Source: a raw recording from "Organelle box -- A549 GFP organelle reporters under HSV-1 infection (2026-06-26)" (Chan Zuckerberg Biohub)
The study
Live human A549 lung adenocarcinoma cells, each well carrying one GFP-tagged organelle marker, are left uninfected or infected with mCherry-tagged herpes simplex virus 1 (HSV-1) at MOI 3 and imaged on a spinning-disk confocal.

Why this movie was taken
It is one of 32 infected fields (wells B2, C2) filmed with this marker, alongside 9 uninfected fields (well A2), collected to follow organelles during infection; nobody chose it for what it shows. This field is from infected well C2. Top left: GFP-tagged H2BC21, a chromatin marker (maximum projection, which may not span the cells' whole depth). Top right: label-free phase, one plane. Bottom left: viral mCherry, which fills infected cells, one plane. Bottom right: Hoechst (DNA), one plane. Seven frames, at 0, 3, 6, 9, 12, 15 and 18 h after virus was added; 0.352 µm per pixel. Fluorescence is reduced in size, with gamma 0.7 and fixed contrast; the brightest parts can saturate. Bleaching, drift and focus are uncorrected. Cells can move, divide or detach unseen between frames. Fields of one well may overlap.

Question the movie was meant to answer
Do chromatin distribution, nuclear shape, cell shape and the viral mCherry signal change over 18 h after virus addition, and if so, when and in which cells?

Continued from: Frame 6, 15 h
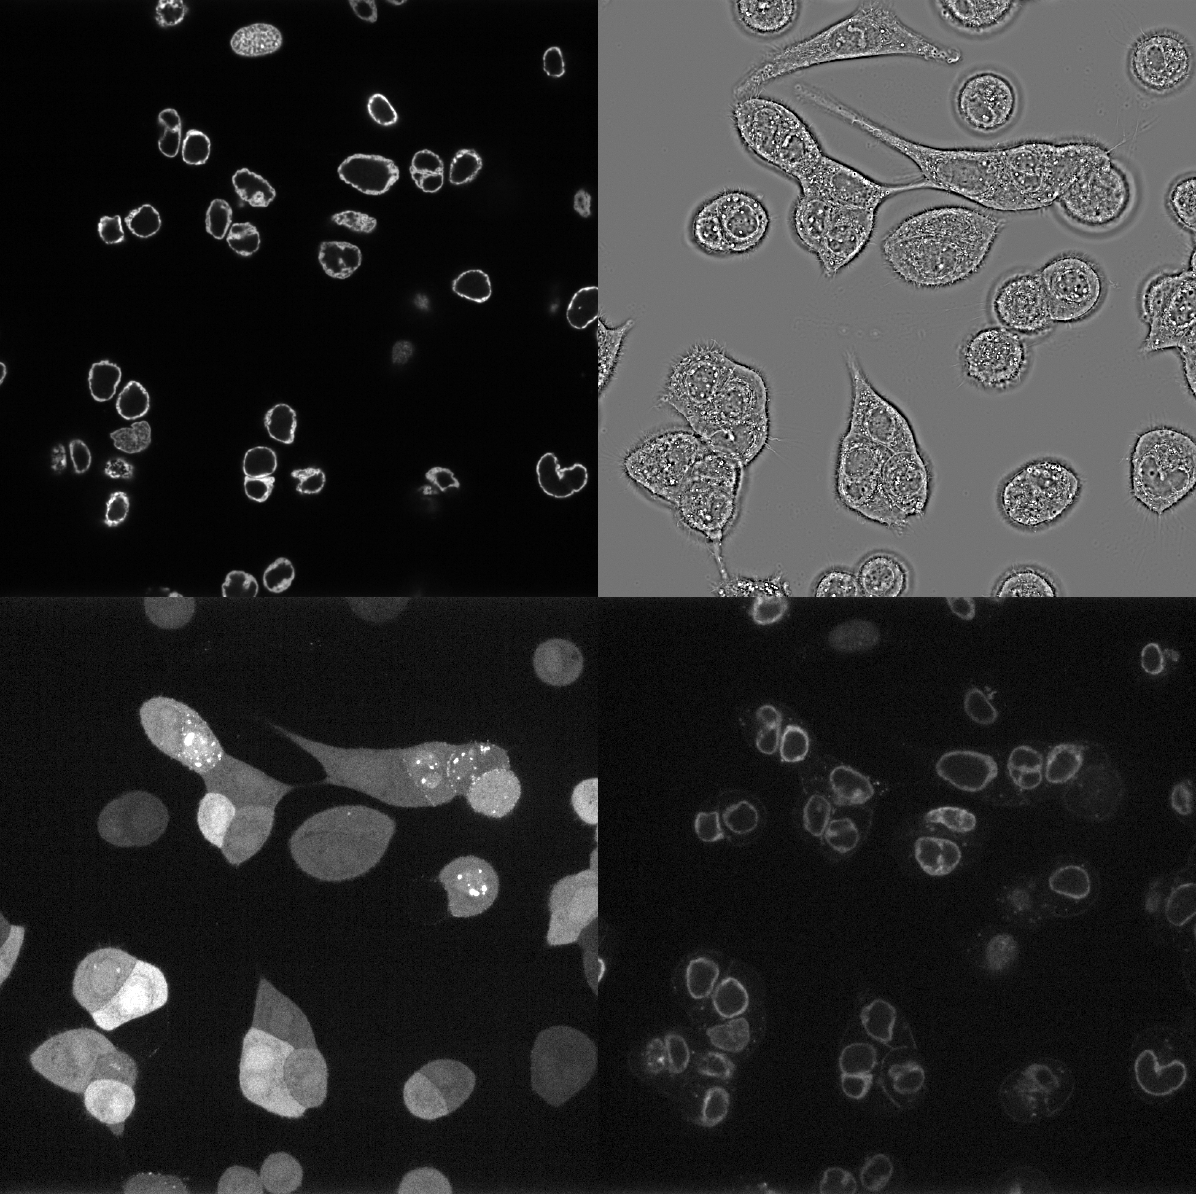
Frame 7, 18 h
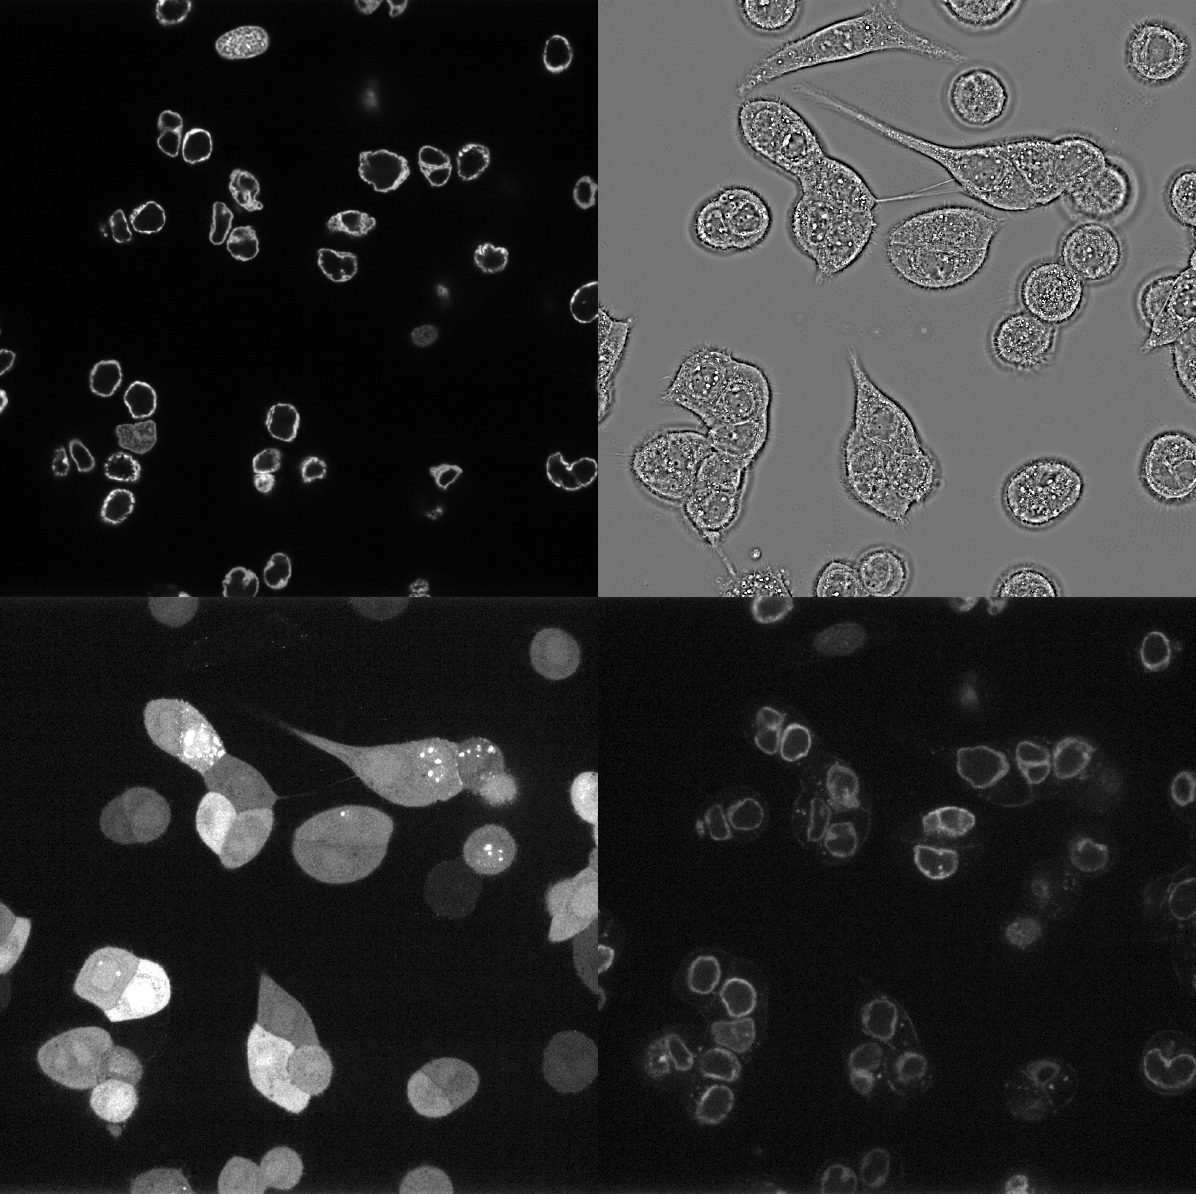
HSV-1 infection is now mostly in a late phase, with few new cells converting: the mCherry-positive share of cell area has levelled off, at about 67%, 72% and 74% over the last three time points. The middle of the three touching rounded cells has become faintly but clearly mCherry-positive, while the lowest stays dark. The long central cell has brightened and shortened, and its link to the cells at left has thinned to a fibre. H2B looks smaller and denser in the brightest cell of the lower central group and crumpled in the punctate rounded cell. Nuclear failure is possible, but in the former H2B and Hoechst look like a slice grazing the shell, so contraction is not established.

Fusion is unlikely in the left compact pair, because its mCherry step has reversed: the cell that was dimmer at 12 h is now the brighter. Each cell is therefore expressing the reporter at its own rate. The even mCherry in the long cell and its neighbour remains compatible with fusion, but phase still shows a contact line there. A similar line divides the two teardrop nuclei.

The punctate cell in the lower-left island again shows an open H2B ring, so its nucleus persists. The top spread cell and cleft nucleus remain textured, with no mCherry beyond a faint haze, which in the cleft cell bright neighbours may cast; specks over the former may be bound or internalised viral material. They are uninfected, resistant or delayed.

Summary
HSV-1 copies its DNA inside the nucleus. In these A549 cells it probably did so in growing replication compartments that pushed host chromatin outward, as seen with labelled H2B in other cells [PMC6832731], though no viral DNA or protein marker confirms this here. At 0 h, H2B and Hoechst filled textured nuclei, most cells were spread, and mCherry was at background. By 3 h many cells had pulled in their edges and H2B gaps had appeared, with mCherry faint in one edge cell. By 6 h several nuclei had become H2B- and Hoechst-rimmed shells, most in mCherry-positive cells. By 9 h this covered much of the culture, and by 12 h most late cells had followed, so the mosaic largely reflected staggered timing. From 12 to 18 h viral expression brightened and mCherry puncta grew in some cells. Some rims crumpled or looked smaller, but focus explained one apparent collapse and may explain others. One nucleus fragmented at 9 h, leaving a blebbed, mCherry-containing cell body at its site. No mitosis was caught in this field at any time and nuclear number stayed near 40, whereas uninfected fields showed mitoses and gained nuclei. At least two cells kept textured chromatin without clear diffuse mCherry to 18 h.

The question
All four features changed. Chromatin displacement is clearest: isolated rings at 6 h, many at 9 h, and most nuclei by 12 h, in both H2B and Hoechst; the uninfected fields checked kept textured nuclei. Nuclei became shell-like and later sometimes looked crumpled, but that late change is entangled with focus. Cells contracted or rounded from 3 h, often before visible mCherry, yet some stayed spread while compartments formed. Cell-covered area fell from about 68% to 62%, 47% and 43% by 9 h, then held at 42%. It also fell in two other infected fields but rose in two uninfected ones (54 to 71%, 50 to 79%), so contraction goes with virus addition, although the inoculum itself is not separated from viral expression. mCherry covered about 15% of cell area at 6 h, 47% at 9 h, 67% at 12 h and 74% at 18 h, usually accompanying or following chromatin displacement, though one textured nucleus at 9 h lay in a faintly positive cell. Three-hour gaps blur the order of events.

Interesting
1. The upper rounded cell had H2B voids at 9 h and a clear H2B and Hoechst ring at 15 h, yet mCherry stayed at background through 18 h. Its virus may have lost or silenced the reporter, or infection may have stalled after replication began. I am fairly sure of the mismatch, unsure of the cause. Staining for ICP8, a late protein and mCherry would test this.

2. The cleft-nucleus cell stayed textured, with at most a faint mCherry haze, among bright neighbours. It may have escaped entry, silenced viral genomes or responded to interferon; in fibroblasts, antiviral signalling starts in rare abortively infected cells [PMC6570482]. Persistence is moderately certain, resistance speculative. Viral-genome FISH, ICP4 and interferon-response staining, or JAK inhibition, would separate these.

3. Some cells built large mCherry puncta over or beside the nucleus while equally bright neighbours stayed diffuse, and one pair showed mCherry along its contact at 9 h. Puncta could be virion assemblies, protein aggregates or lysosomal material; the pattern is clear, its identity uncertain. Three-dimensional imaging with capsid, Golgi and lysosome markers, or correlative electron microscopy, would decide.

